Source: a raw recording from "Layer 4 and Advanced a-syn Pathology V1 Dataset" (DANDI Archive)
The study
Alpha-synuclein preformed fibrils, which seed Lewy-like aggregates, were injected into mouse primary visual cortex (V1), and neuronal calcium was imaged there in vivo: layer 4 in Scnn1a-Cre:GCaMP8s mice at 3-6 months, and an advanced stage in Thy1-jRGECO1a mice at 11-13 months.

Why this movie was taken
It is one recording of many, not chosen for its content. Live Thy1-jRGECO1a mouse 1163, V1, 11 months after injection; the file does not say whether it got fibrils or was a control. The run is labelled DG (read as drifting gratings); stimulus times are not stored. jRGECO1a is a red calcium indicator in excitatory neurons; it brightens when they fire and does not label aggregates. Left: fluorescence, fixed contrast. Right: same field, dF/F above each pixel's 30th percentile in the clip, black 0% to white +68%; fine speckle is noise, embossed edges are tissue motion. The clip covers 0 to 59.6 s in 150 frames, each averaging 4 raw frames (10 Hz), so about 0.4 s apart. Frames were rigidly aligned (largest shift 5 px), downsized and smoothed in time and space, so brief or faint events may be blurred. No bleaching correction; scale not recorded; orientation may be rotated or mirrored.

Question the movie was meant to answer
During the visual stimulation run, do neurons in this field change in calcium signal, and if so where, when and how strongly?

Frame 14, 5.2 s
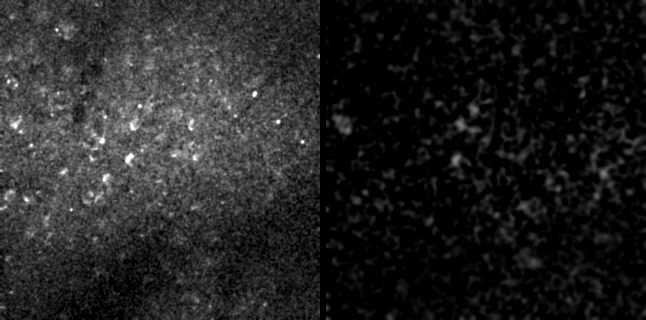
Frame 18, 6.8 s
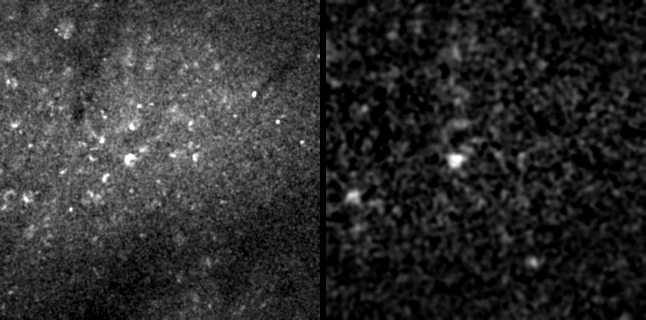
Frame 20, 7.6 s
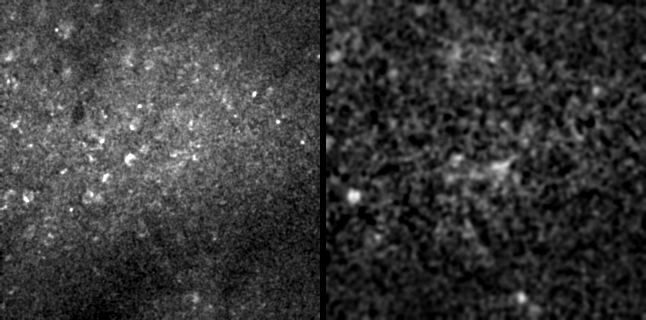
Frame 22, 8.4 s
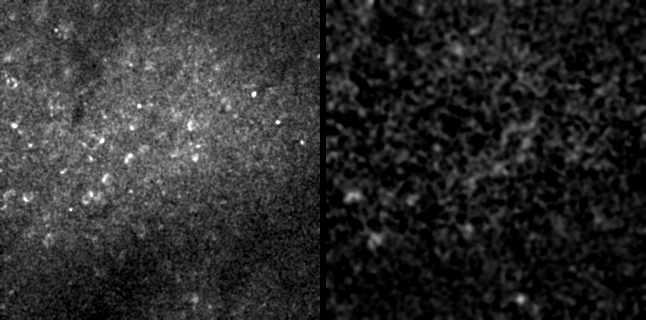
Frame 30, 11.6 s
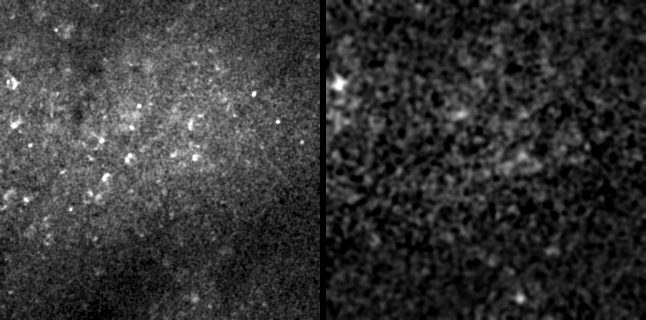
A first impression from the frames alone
One neuron's bursts keep a fixed phase of the four-second cycle, about 1 s ahead of the neuropil peak. The strong episodes noted for this cell (about 3, 26, 35, 42.5 and 50.5 s) all fall roughly 2.4-3 s into an 8 s period. The weak episodes at 22.4-23.2 and 46.0-46.8 s sit at a similar point of the 4 s cycle, but in the alternate half of the 8 s period. The neuropil peaks later, near 3.6-4 s of each cycle. The summary says bursts in general did not gather at one phase, so this cell may be an exception. A strong/weak alternation could mean it answers one stimulus in a recurring sequence strongly and another weakly, or prefers a different stimulus phase (for example the blank or the onset) from the neuropil. The pattern was picked after the fact, the expected times near 11 and 19 s have no noted burst, and a weak rise at about 40.8 s is off phase. Chance is therefore a real alternative.

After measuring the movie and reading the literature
Two overlapping signals follow a four-second stimulus rhythm
A bright spot taken for one neuron in a mouse's visual cortex is better read as two overlapping signal sources, the lower clearly and the upper loosely tied to a four-second rhythm seen in grating runs, so the strong/weak alternation first noticed is not supported and partly comes from mixing them.

First, what could not be tested: no grating log exists, only 60 s (15 cycles) of the run is available, and these cells were not recognised in another movie. The cause of the rhythm is therefore inferred.

The first reader saw one large neuron whose bursts kept a phase of a 4 s cycle, ahead of the neuropil, with strong/weak alternation over 8 s. The timing largely holds; the alternation is not supported, and 'one neuron' probably is wrong.

Timing. Eleven of 12 peaks lie 2.0-3.2 s into the cycle, or 13 of 16 when small peaks count. The spectrum peaks at 4.00 s. Cycle-shift shuffles give p=5e-6, about 0.0013 after 256 spots, and cycles without strong bursts are locked too. A harsher autoregressive null gives only 0.009, which correction would remove. The lead over field neuropil is 0.82 s (95% 0.53-1.10). Three of 17 locked spots here lead by at least 0.5 s, so the lead is a minority pattern but not unique.

Rhythm. It appears in 4 of 4 other grating movies (7-59 of 120 spots) and in 0 of 120 spots in one spontaneous movie of this mouse. Identical processing in that movie argues against an averaging artefact. A 4 s stimulus cycle is the simplest reading. It also means the object is one of several driven sites.

One cell or two. An upper ring lights alone at 22.8, 40.4 and 46.4 s; a lower oblique body at 3.2, 14 and 42.8 s; both at 26.4, 35.2 and 50.8 s. Unmixing finds the same two footprints, and the ratio of second to third component exceeds all 38 control spots. Focus shift is unlikely, as the surrounding field is unchanged, but a z-stack would be needed. Burst-map correlations alone do not separate this object from controls.

The lower source is securely locked: 11 of 11 peaks. The upper is looser: 9 of 13, with clear off-phase bursts at 20.0 and 40.4 s, and p=0.095 after removing the lower trace. The 'weak' episodes at 22.4 and 46.4 s come mainly from the upper source, so mixing explains part of the alternation, which is not significant anyway (p=0.13; lower alone 0.048 uncorrected).

Known ground. False transients from neighbouring cells (PMC8815790) and grating responses in this mouse line (PMC6181368) are established. No source paper was found, and the animal's treatment is unknown, so nothing here bears on fibrils. The practical lesson is to segment this object as two sources before measuring tuning.

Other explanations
1) Chance after picking one cell. Against: shift-shuffle p=5e-6, weak cycles locked. For: order-8 AR p=0.009. Probability 0.05 for the lower source; 0.35 that the upper is not locked on its own.
2) One neuron seen at shifting focus. Against: field similarity 0.851, 0.850, 0.843 in lower, upper and joint bursts; upper-minus-lower r=-0.08 with it, |r|<=0.25 with field components. Not excluded without a z-stack. Probability 0.1. One neuron plus its own or another dendrite: 0.05.
3) Screen light leak. Against: object 11.9% at 4 s, ring 2.7%, punctum 0.9%; dark areas show less in raw units (1.27 vs 3.33). Small leak in the neuropil signal not excluded, which would change the meaning of the lead.
4) Neuropil contamination. Against: amplitude 12.9, 12.2, 11.9% and phase 2.81-2.74 s for subtraction 0, 0.7, 1. Probability 0.02.
5) Processing: averaging 4 raw frames and 1-2-1 smoothing blur timing and lengthen bursts but have no 4 s period; the spontaneous movie, processed alike, shows 0 of 120. The choice of 60 s from 150 s could favour or hide the pattern. Resizing and smoothing in space could merge two cells, but not create two footprints from one.
6) 8 s alternation as a real stimulus sequence. p=0.13; lower alone 0.048 uncorrected. Probability 0.12.
7) Behaviour at 4 s. Against: same period in several mice. Probability 0.04.

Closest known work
PMC8815790 (nearest; passages opened): neighbouring sources cause false transients whose spatial profile does not match the neuron, unmixed by NMF. Same: the mixing seen here. Differs: method paper, other data.
PMC6181368 (passages opened): Thy1-jRGECO1a mice, V1, 8-direction drifting gratings, neuropil r=0.7. Same: indicator, area, stimulus class. Differs: mice not in a fibril study, known stimulus times.
PMC8643497 (passages opened): fibril seeding, calcium imaging in somatosensory cortex, more activity and synchrony. Differs: area and stimulus; no such result in the passages read.
PMC7092962 (abstract; passages): many mouse V1 neurons respond to gratings, more with depth.
PMC5871355 (abstract only): demixing overlapping sources in microendoscopic data.
Left as new: only this instance in this recording; no new kind of result.

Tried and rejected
Fixed repeating order of eight stimuli (32 s): cycle amplitude correlation -0.66 at lag 8, 0.23 and 0.36 at lags 2 and 6. Neuropil phase relative to run start: 2.94, 3.79, 0.52, 0.90, 2.74 s in grating runs, so onset not recoverable and no common trigger phase. Cell amplitude following neuropil amplitude: r=-0.08. Third NMF component: diffuse, not locked (p=0.17). Low p for an 8 s fold (0.0004): expected from the 4 s rhythm, not counted. My earlier use of anticorrelated burst maps (-0.42) as strong evidence: weakened, as the maps at 14 and 22.8 s are weak and controls reach as low as -0.21. Earlier Rayleigh p values assume independent peak times and were not relied on.

